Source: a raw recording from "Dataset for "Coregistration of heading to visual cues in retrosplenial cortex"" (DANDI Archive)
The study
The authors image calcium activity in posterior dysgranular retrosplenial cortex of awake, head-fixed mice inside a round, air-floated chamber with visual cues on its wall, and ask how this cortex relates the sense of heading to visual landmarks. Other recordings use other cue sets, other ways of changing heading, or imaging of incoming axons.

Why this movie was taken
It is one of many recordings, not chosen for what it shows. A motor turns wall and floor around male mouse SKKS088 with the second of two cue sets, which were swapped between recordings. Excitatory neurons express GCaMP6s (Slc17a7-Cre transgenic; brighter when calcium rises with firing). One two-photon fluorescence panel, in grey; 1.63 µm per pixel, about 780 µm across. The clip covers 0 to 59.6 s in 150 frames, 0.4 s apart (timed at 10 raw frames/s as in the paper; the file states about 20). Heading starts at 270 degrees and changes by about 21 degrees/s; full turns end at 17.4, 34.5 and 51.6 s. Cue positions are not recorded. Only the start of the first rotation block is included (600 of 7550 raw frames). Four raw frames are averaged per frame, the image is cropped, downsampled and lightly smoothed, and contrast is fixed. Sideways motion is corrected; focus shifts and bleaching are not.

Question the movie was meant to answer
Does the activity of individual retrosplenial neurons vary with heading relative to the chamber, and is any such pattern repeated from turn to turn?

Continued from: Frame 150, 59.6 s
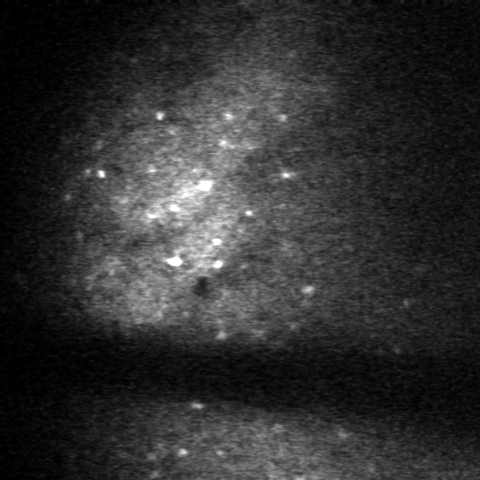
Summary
Excitatory retrosplenial neurons combine visual and head-direction inputs. When they fire, calcium enters and GCaMP6s brightens, then fades over a second or more. Here, activity passed among neurons in staggered bursts over almost three and a half turns. The clearest pattern belongs to a soma between two vessel-like gaps, the member of the first touching pair nearer the vessel. It was bright for most of the clip but paused once in each full turn, near 12 to 15, 28.8 to 31.6 and 45 to 49.6 s. Two middle neurons lit together at 9.2 s; the upper stayed active to about 37 s, while the lower fired at 9.2 to 10.8 and 12.4 to 14.0 s, for long periods from 20.8 to 36 s, and again at 47.6 to 49.6 s. A lone cell was bright near the start of the first two turns and then silent. The brain moved sideways at 10.0 s and strongly at 14.4 to 15.6 s, when focus was also lost; earlier changes at 1.6 and 6.4 s were mostly single cells.

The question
The movie answers this only partly. Individual neurons vary during rotation, and one does so in a repeated way. The soma between the gaps fell after about 240, 240 and 220 degrees of the three turns and recovered after 310 to 320 degrees, at chamber headings of roughly 150 to 230 degrees. Its time courses correlate at 0.82 to 0.89 between turns, and shifting the turns at random matches this about once in a thousand tries. The match remains after removing the activity shared by all cells, and the middle pair was bright during the pauses. However, it is the best of 134 cells, movement overlaps the first pause, and only three turns are covered. Other candidates are weaker: the lower middle cell was active near 280 degrees in all three turns but often elsewhere; a small cell beside the vessel peaked at 20.4 and 37.2 s but not in the first or fourth turn; the lone cell repeated once. Most cells did not repeat. Anything else that recurs once per turn, such as a sound or vibration from the motor, could mimic heading tuning.

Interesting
1. A broad response with a pause may be useful. The soma could be driven by most views and suppressed, or left undriven, at a particular cue or heading. I am fairly confident that the pause repeats, and unsure of the cause. Many more turns, both directions, cue rotation and darkness would separate visual from motor-linked explanations.

2. Overall activity may follow internal state. More cells stand out at 21.2 and 59.6 s than at 45.6 s, although headings differ, and average activity did not repeat from turn to turn. Arousal or movement could drive this, as could focus. Confidence is low to moderate. Pupil and running records, with a calcium-independent label as a depth control, would test it.

3. Neighbouring neurons may receive different inputs or differ in excitability. Members of the first touching pair, about 15 µm apart, parted after 7 s, and the middle pair, about 34 µm apart, differed in burst length. I am confident that their activity differs, but not of the cause. Mapping their inputs would help.

